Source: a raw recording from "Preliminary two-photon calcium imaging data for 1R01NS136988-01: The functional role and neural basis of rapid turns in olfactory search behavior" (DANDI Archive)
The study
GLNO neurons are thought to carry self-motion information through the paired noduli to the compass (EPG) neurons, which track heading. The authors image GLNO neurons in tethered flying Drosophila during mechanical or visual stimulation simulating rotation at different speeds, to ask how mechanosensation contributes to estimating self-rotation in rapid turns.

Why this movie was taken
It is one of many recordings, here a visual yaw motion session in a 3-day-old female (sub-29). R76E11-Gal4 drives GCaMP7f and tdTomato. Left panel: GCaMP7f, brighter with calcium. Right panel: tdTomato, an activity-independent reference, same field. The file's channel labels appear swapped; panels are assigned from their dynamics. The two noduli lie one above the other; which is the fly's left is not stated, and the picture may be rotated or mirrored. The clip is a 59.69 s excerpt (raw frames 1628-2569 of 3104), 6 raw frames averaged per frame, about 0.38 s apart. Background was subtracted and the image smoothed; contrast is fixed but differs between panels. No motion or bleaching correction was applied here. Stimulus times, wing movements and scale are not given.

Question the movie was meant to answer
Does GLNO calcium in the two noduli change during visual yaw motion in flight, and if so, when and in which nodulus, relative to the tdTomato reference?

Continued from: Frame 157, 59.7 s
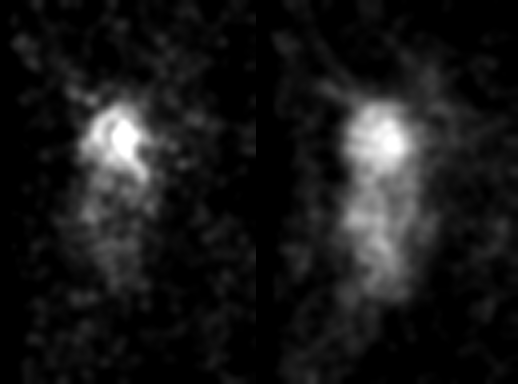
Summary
GLNO neurons carry self-motion signals from the lateral accessory lobe and gall to the noduli. They contact PEN neurons (PMC9477501), which are thought to shift the EPG heading bump; activating GLNO neurons inhibited PEN neurons in isolated circuits (PMC6150698). Here, GLNO terminals alternated between weak, nearly balanced calcium (0.0, 9.9 s) and strong activity mainly in one nodulus. The lower nodulus was active around 1.5, 14.2–15.7, 22.6–23.3, 24.9–25.3 (moderately), 26.4–28.3, 35.6–37.9, 39.8–40.9 and, with an interruption, 48.2–53.6 s. The upper led around 3.1–3.8, 7.7–9.2, 13.0–13.4, 17.2–21.8, 30.6–34.4, 42.9–47.1 (with a lapse at 46.3) and 55.9–59.7 s.

Some switches were direct handovers (14.2, 35.6 s); others followed quiet gaps (30.6 s). Episodes lasted from about one second to several seconds. Rises probably reflect bursts of firing that let calcium into terminals; falls, calcium clearance once firing drops. Such an imbalance would probably restrain PEN neurons more on one side and help update heading, but neither PEN nor EPG activity was recorded.

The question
Yes in part. GLNO calcium clearly changes in both noduli, mostly in opposition, during a visual yaw session. Between quiet and active frames GCaMP7f rises about threefold in each nodulus, and tdTomato by only about 15%. That small tdTomato change follows each nodulus's own GCaMP7f at the same moment and in the same pattern of terminals, opposite in sign on the two sides. This is better explained by some GCaMP7f light entering the reference channel than by movement, and it cannot produce the alternation.

The timing is informative. The balance between the noduli repeats every 12 to 13 s: upper-side starts at 17.2, 30.6, 42.9 and 55.9 s, lower-side starts at 22.2, 35.6 and 48.6 s. Two other flies in visual yaw sessions show a weaker recurrence close to this, and three in mechanosensory sessions lack it. A shared visual programme therefore probably paces the activity, directly or through the steering it evokes, and purely spontaneous switching is unlikely. The movie cannot show which direction drives which side, or separate visual drive from the fly's own turning, without stimulus times and wing records.

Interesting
First, sustained activity often dips and recovers on the same side (upper: 20.7–21.8, 33.7–34.4, 44.8–45.2, 57.4–58.2 s; lower: 51.3–52.0 s). Because the sequence of bouts also repeats from cycle to cycle, the dips may follow changes in rotation speed or turn effort rather than adaptation alone. I am fairly sure of the dips, not the cause. Aligning them to the stimulus record and wing tracking would tell.

Second, the sides are not strictly reciprocal: the lower is recruited twice in succession (24.9 and 26.4 s, 48.6 and 52.0 s), both share moderate activity at 46.3 s, and the upper dips at 57.4 s without lower recruitment. Separate excitation may combine with mutual inhibition. I am moderately confident; silencing one side's GLNO neurons while imaging the other would test it.

Third, each nodulus seems to have its own active axons. The neurite bundle below brightens in lower-side episodes to about twice its level in upper-side ones, and the outward neurite above does the reverse, with little tdTomato change. The bundle sometimes peaks a little later than the terminals (37.5 s), so calcium may build up more slowly in axons. I am fairly confident of the pairing, less of the delay. Faster volumetric imaging, with electrophysiology, would help.

